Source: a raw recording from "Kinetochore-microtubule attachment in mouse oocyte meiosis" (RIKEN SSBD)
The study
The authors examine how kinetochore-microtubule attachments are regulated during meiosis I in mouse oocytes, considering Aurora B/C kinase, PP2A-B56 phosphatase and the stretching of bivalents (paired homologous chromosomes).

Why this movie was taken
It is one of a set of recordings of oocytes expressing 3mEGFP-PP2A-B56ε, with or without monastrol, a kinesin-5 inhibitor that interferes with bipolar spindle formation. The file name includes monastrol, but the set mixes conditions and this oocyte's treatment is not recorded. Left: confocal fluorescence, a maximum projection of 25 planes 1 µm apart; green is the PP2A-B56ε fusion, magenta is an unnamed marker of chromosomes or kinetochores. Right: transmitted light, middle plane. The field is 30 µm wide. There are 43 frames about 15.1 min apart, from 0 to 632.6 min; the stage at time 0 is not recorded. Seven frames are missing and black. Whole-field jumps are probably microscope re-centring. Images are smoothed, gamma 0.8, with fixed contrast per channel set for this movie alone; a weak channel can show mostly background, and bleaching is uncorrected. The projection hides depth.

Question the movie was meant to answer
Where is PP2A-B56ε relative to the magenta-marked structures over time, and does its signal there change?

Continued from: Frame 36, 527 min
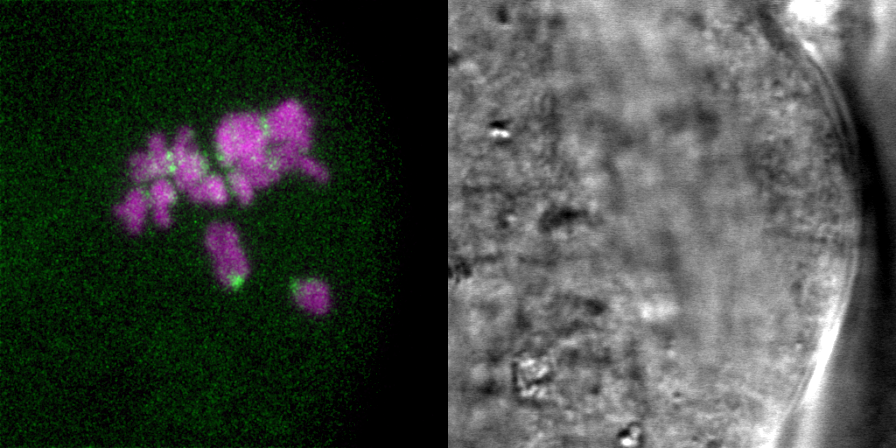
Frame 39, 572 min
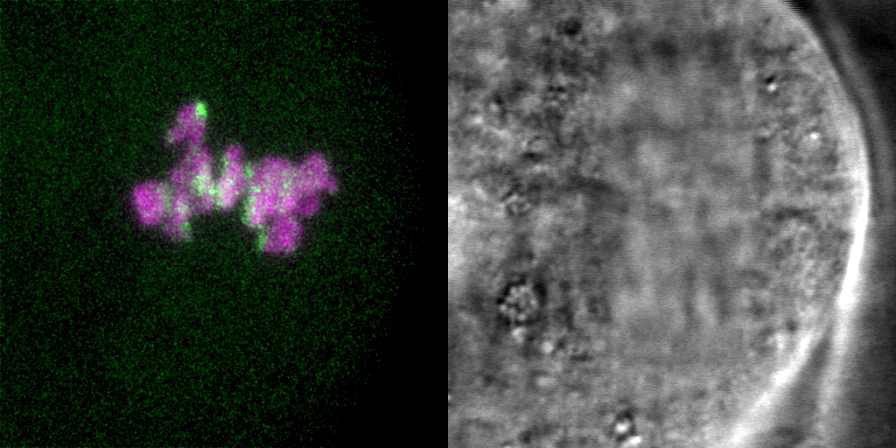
The oocyte has nearly completed meiosis II congression: both outlying dyads joined the band between 527 and 542 min, the farther one from roughly 8 µm away. At 572 min most dyads form an irregular plate about 14 µm long. Transmitted light shows a smooth, granule-poor region of similar width, extending perpendicular to the plate and roughly parallel to the cortex. This is probably the spindle and supports the orientation inferred earlier.

One dyad projects toward one presumed pole, with the brightest PP2A-B56ε focus at its pole-facing tip, much like the 527 min outlier. Whether it is the same dyad is unclear. In other cells, B56 localises to kinetochores or centromeres of unattached chromosomes through BubR1 (PMC4930772); here the dyad may be held mainly by one pole.

The other dyads gain PP2A-B56ε too: the signal relative to chromatin rises by about half over these 45 minutes, as more and brighter foci appear within the plate, mostly in its middle. Chromatin does not brighten in step, so this is probably real recruitment, and it continues as the chromosomes align. Sister separation is not evident.

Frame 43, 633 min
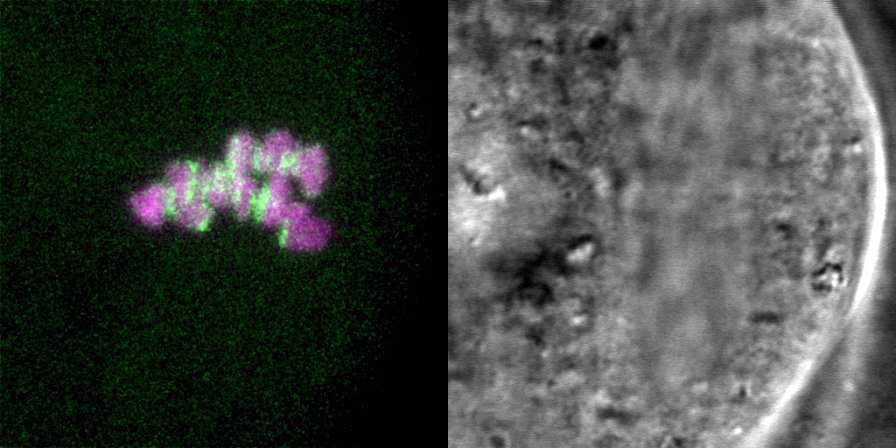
The oocyte completes most of its meiosis II alignment and then holds its sister chromatids together, consistent with metaphase II. The pole-directed dyad is back against the plate by 587 min, and no single tip focus dominates at 633 min, as expected if unaligned kinetochores carry extra PP2A-B56ε. The plate stays about 14 µm long but keeps changing outline and tilt, ending forked at its cortical side, so dyads still shift or the spindle turns.

PP2A-B56ε continues to accumulate after alignment, by about 40% relative to chromatin over the hour, roughly double the 527 min level. Foci merge into short streaks across much of the plate, many running roughly along the presumed spindle axis, as paired sister centromeres or their linking chromatin might. At the plate's ends, chromosome bodies carry the signal on their inward side. Mouse centromeres lie near chromosome ends, so the spindle probably holds these centromeres while the arms extend outside it. In human cells B56ε is mainly centromeric, and this isoform has the motif that binds the cohesin protector Sgo2 (PMC6398977), so much of this pool may be centromeric rather than kinetochore-bound.

Other unfertilised mouse eggs arrest here because Emi2 inhibits APC/C; this hour without sister separation fits, but is too short to prove arrest.

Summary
Unseen microtubules disperse, orient and align the chromosomes, while PP2A-B56ε accumulates progressively at their probable kinetochores or centromeres. The oocyte begins in probable prometaphase I, with its condensed bivalents clustered. By 60-90 min they surround a chromosome-free centre. Many share an axis by 151 min, and more have opposite-end PP2A-B56ε foci by 166-196 min. Their axis then turns until about 271 min without a plate forming, inside a nearly round granule-poor region. That region elongates as they gather across it at 316 min, and by 377 min they form a compact, staggered array. Homologs probably separate between 377 and 392 min, so the spindle was functionally bipolar by then; this argues against lasting full monastrol block but does not reveal the treatment. At 422 min PP2A-B56ε fills a probable midzone bar. Dyads loosen by 467 min, scatter to about 25 µm at 497 min, and regroup by 527 min. They form an irregular plate by 572 min, and sisters remain together through 633 min, consistent with metaphase II.

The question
The movie largely answers it for this oocyte. PP2A-B56ε begins without clear foci (0-30 min), appears weakly on bivalents from 60 min, and marks opposite tips of many by 166 min. Relative to chromatin its signal rises about fourfold from 151 to 301 min, levels off by 316 min and dips slightly before anaphase. Most foci vanish between 377 and 392 min, while a midzone pool is intense at 422 min. Weak foci return by 467 min, triple between 497 and 527 min and double again by 633 min, reaching nearly three times the meiosis I peak. Other recordings in the set differ. One oocyte that never divided, its bivalents staying around a clear centre, also gained signal for hours, from about 210 to 560 min. Two that divided had strong foci by 45-75 min that then faded. Treatments are unrecorded and each movie has its own contrast, so neither dependence on stretching nor an effect of monastrol is established.

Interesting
PP2A-B56ε rises fourfold while the rods hardly lengthen, and it also rises in the oocyte that never divides. A tension-independent timer, proposed for mouse oocytes (PMC7072534), would explain this. Confidence is moderate, because two other oocytes show an early peak; compare known treatments and expression levels with kinetochore and tubulin markers.

The probable midbody keeps an intense PP2A-B56ε bar at 482-497 min, while the dyads are already in prometaphase II. It may regulate abscission independently of chromosome re-entry into meiosis. Persistence here is clear, but neither of the two other dividing oocytes shows a comparable bar in the available frames. Co-label midbody proteins, measure turnover and test expression level.

Dyads regroup from about 25 to 15 µm between 497 and 527 min, whereas bivalents take hours to gather in meiosis I. In other mouse oocytes a bipolar spindle takes about 3.4 h to establish in meiosis I but forms within minutes in meiosis II (PMC7253481), so the contrast may be normal, although drug treatment could also slow meiosis I. PP2A-B56ε triples in the same half hour; image both with labelled tubulin to see which comes first.

